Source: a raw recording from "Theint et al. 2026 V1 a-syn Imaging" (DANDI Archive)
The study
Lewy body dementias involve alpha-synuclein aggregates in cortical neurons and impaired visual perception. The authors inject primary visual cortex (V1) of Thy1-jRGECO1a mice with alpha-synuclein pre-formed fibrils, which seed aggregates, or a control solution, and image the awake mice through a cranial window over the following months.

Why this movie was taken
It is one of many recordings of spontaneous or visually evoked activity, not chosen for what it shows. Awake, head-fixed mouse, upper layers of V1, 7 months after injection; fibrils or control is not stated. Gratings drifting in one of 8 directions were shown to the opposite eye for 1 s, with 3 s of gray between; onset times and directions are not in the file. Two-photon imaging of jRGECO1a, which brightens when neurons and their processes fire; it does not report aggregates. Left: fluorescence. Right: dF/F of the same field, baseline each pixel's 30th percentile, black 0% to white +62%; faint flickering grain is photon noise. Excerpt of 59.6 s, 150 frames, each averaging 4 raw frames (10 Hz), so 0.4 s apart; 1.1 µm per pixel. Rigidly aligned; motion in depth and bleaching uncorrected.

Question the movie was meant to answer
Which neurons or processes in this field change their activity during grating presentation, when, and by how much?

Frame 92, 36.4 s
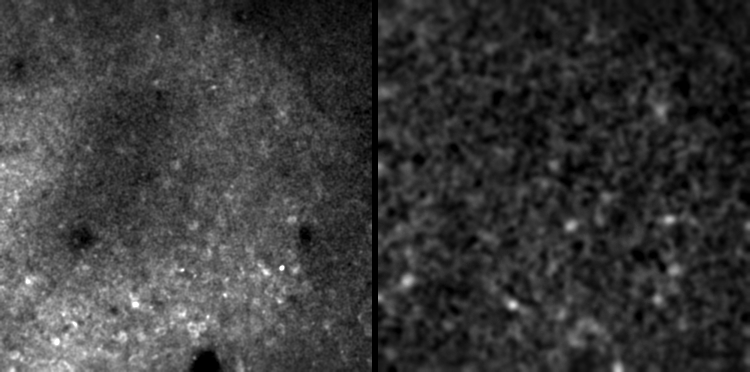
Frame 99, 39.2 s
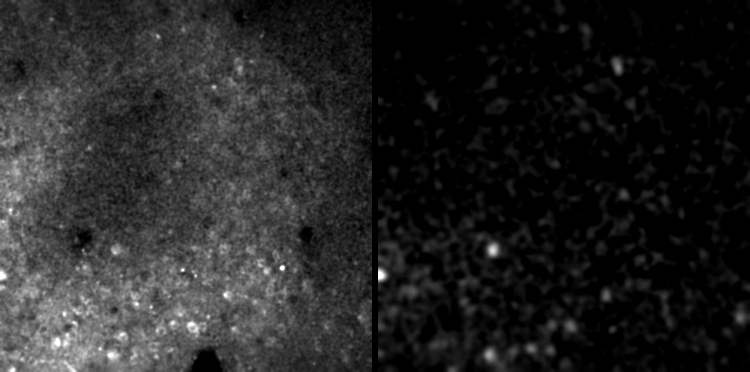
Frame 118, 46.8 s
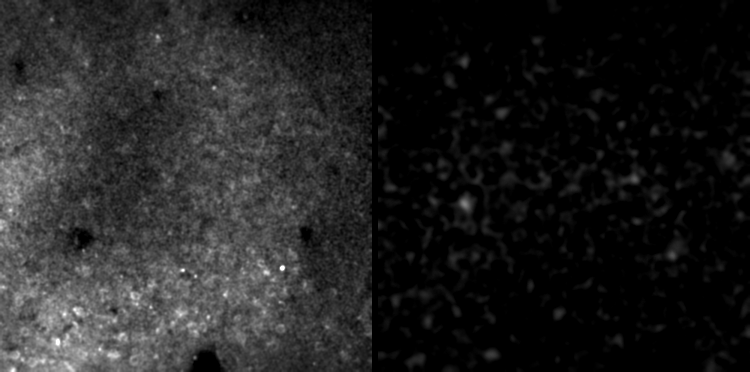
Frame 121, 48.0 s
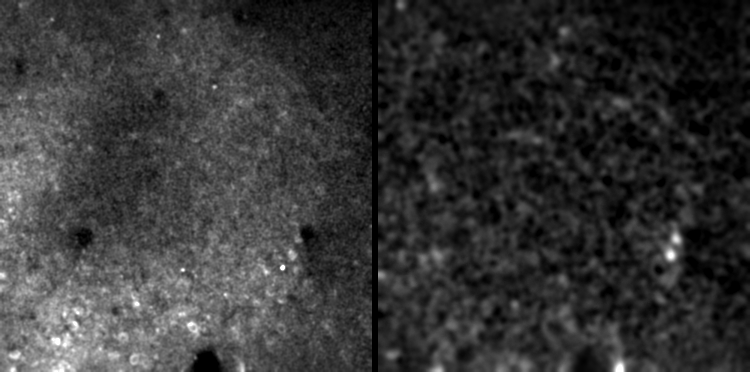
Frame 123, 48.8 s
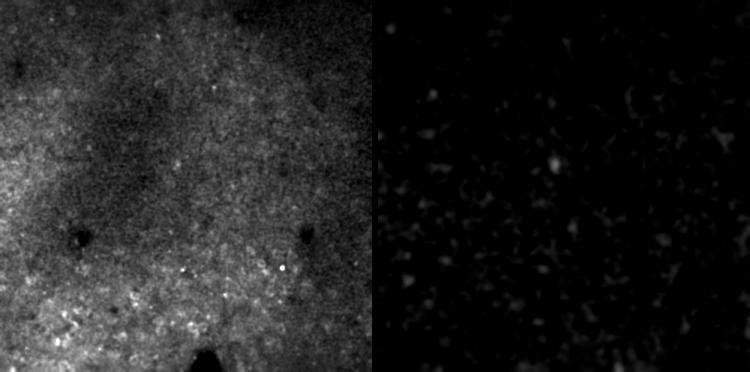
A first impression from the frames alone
Diffuse signal is regional at times, not field-wide, and the active side switches. The notes treat the diffuse signal as one field-wide variable, but several frames show opposite regional patterns. At 30.4 and 42.4 s the left and lower-left neuropil is near zero while the upper right keeps diffuse dF/F. At 38.8 s the lower band is raised and the upper field is low, and at 40.8 s the top is dark while the lower middle is lit. At 50.8 s a patch right of the dim region is active over a silent lower left. Possible biology: separate pools of afferent or recurrent input, a retinotopic difference, or slow waves crossing the field. The main rival is optical. The lower part shows crisp somata and the upper part mostly haze, so the plane may be tilted, and a small axial movement could brighten one side and dim the other. Regional bleaching could add to the late dark lower left.

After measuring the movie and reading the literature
Background brain glow sometimes favors one side
The hazy background signal in this patch of mouse visual cortex mostly rises and falls everywhere at once, but a smaller part tilts smoothly across the field, as in five other recordings checked, and this movie alone cannot tell whether local brain activity or slight up-and-down movement of the tissue causes it.

The cause cannot be decided here: measuring depth motion needs a z-stack or an activity-independent channel, and neither exists for this excerpt.

The reader saw that the hazy calcium signal between cells in mouse V1 is sometimes high on one side of the field and low on the other. That is seen. In tiles free of bright and active structures, the lower left stood 7.8% above its trend at 38.8 s with the upper right at -0.2%; at 42.4 s it was -5.4% against +2.9%. Interleaved pixel halves give the same residual (r=0.91), so it is not photon noise.

It is a small component. One shared signal carries 81% of tile variance, the gradient about 10%. The ends of the field have clearly opposite signs in 8 of 150 frames, and only one of the reader's frames (107) is among them. The dF/F floor makes a tilt of a few percent look like one side switching off. All six movies, from three mice and including a spontaneous recording of this mouse, contain a similar smooth residual, and correlation falls with distance in all six.

A neural part is suggested. The side whose haze is up tends to have more cell events: r=0.22, time-shift p=0.014. In the spontaneous movie this holds at 9 of 9 settings. In the main movie it fails at the strictest event threshold and explains about 5% of the gradient. Of the six movies, two keep the link after structural regression. Frames with the upper right higher (77, 107, 128) show no matching excess of active cells.

Motion in depth through a tilted plane is about as likely. The gradient follows brightness (r=-0.80). Structural proxies explain 34% of it, against 10% by chance, and beat chance in 6 of 6 movies. Dimming structures also covary with it (r=0.29). But these proxies carry activity: static-spot contrast falls as the haze rises (r=-0.77).

Lateral motion, scan timing and bleaching are not main causes. No travelling wave is resolved at 0.4 s. Locking to 4 s appears even in the movie without gratings (p=0.007), so it does not show a stimulus effect. Frame averaging cannot make opposite signs, but hides timing.

Coherent V1 neuropil that decorrelates gently with distance during gratings is published (PMC5519560), and depth motion is a documented confound (PMC7318612). The source paper could not be opened. This is a real, ordinary pattern of unsettled cause.

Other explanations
1. Tilted plane plus axial motion (about 40% as the dominant cause). For: PC1 is a linear gradient aligned with brightness (r=-0.80); structural proxies explain 34% of PC1 in main vs mean 10%, 95th percentile 16%, in time-shifted nulls, and exceed the null's 95th percentile in 6 of 6 movies (up to 72% vs 22% in other5); PC1 has no positive skew (-0.08); dimming structures covary with it. Against: lateral shift explains only 2%, though depth motion need not follow lateral shift; the proxies carry activity too (static-spot contrast vs global r=-0.77), so 34% is not a clean estimate either way. 
2. Glow from active cells spilling into tiles: excluding 15 um round every active cell leaves the main link (r=0.22-0.26 at thresholds 3 and 4), 22 um weakens it at threshold 4 (r=0.15, p=0.07, fewer tiles and cells); in other5 it is lost at 22 um. May contribute; cannot explain other6. 
3. Bleaching or slow drift (under 5%). Slopes -6.1 to -10.0 %/min; lower left -8.7, upper right -6.7, against 6-8% differences that come and go and remain after detrending. Adds to the late dark lower left. 
4. Line-scan timing (under 5%): vertical gradient vs derivative of global trace -0.09; bottom-after-top lag 0.019 s. 
5. Travelling waves or separate input pools: no lag resolvable at 0.4 s; not shown (under 10%). 
6. Unequal grating drive: main PC1 locks weakly to 4 s (p=0.010, 14% of its variance), lost after structural regression (p=0.108); PC1 also locks in the spontaneous movie with no gratings (p=0.007), so this test is not specific to stimuli. 
7. Photon noise: rejected (split-half 0.91).

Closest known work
PMC5519560 (passages opened), the nearest: mouse V1 layer 2/3 neuropil viewing moving gratings is highly coherent, its noise correlation falls with distance (about 11% by 200 um), and is lower and described as more heterogeneous in quiet wakefulness. Same: V1, two-photon, gratings, dominant shared neuropil signal with gentle distance decay (ours about 0.92 to 0.81 by roughly 200 um). Differs: OGB and GCaMP6s, 200-250 um fields, stimulus means removed. Left as new: only the wider field (to about 400 um) and the red indicator; no new principle. PMC7318612 (passages opened): axial shifts of several microns give apparent activity in awake V1; same as the main rival, but boutons and another reporter. PMC8632658 (not opened, abstract only): propagating waves in barrel cortex; we resolve none.

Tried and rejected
Bleaching, photon noise, line-scan timing and lateral shift were measured and rejected as main causes. Lags: none above the 0.4 s sampling. Structural proxies as an axial-motion regressor: they carry activity and cannot settle it. The first negative control for cell events was undefined, was redone with a looser threshold, and came out positive in main (r=0.29), against my reading. Threshold and halo-exclusion checks weakened the cell-event link in main, other3 and other5. The 4 s fold was positive in a movie without gratings, so it is not trusted as a stimulus test.
Processing: the 4-frame averaging cannot create opposite regional signs lasting a frame or more, but hides timing below 0.4 s; the 30th-percentile floor exaggerates the contrast; rigid alignment leaves depth motion in; the 59.6 s excerpt limits statistics. One projection plane was imaged, so tilt is untestable.

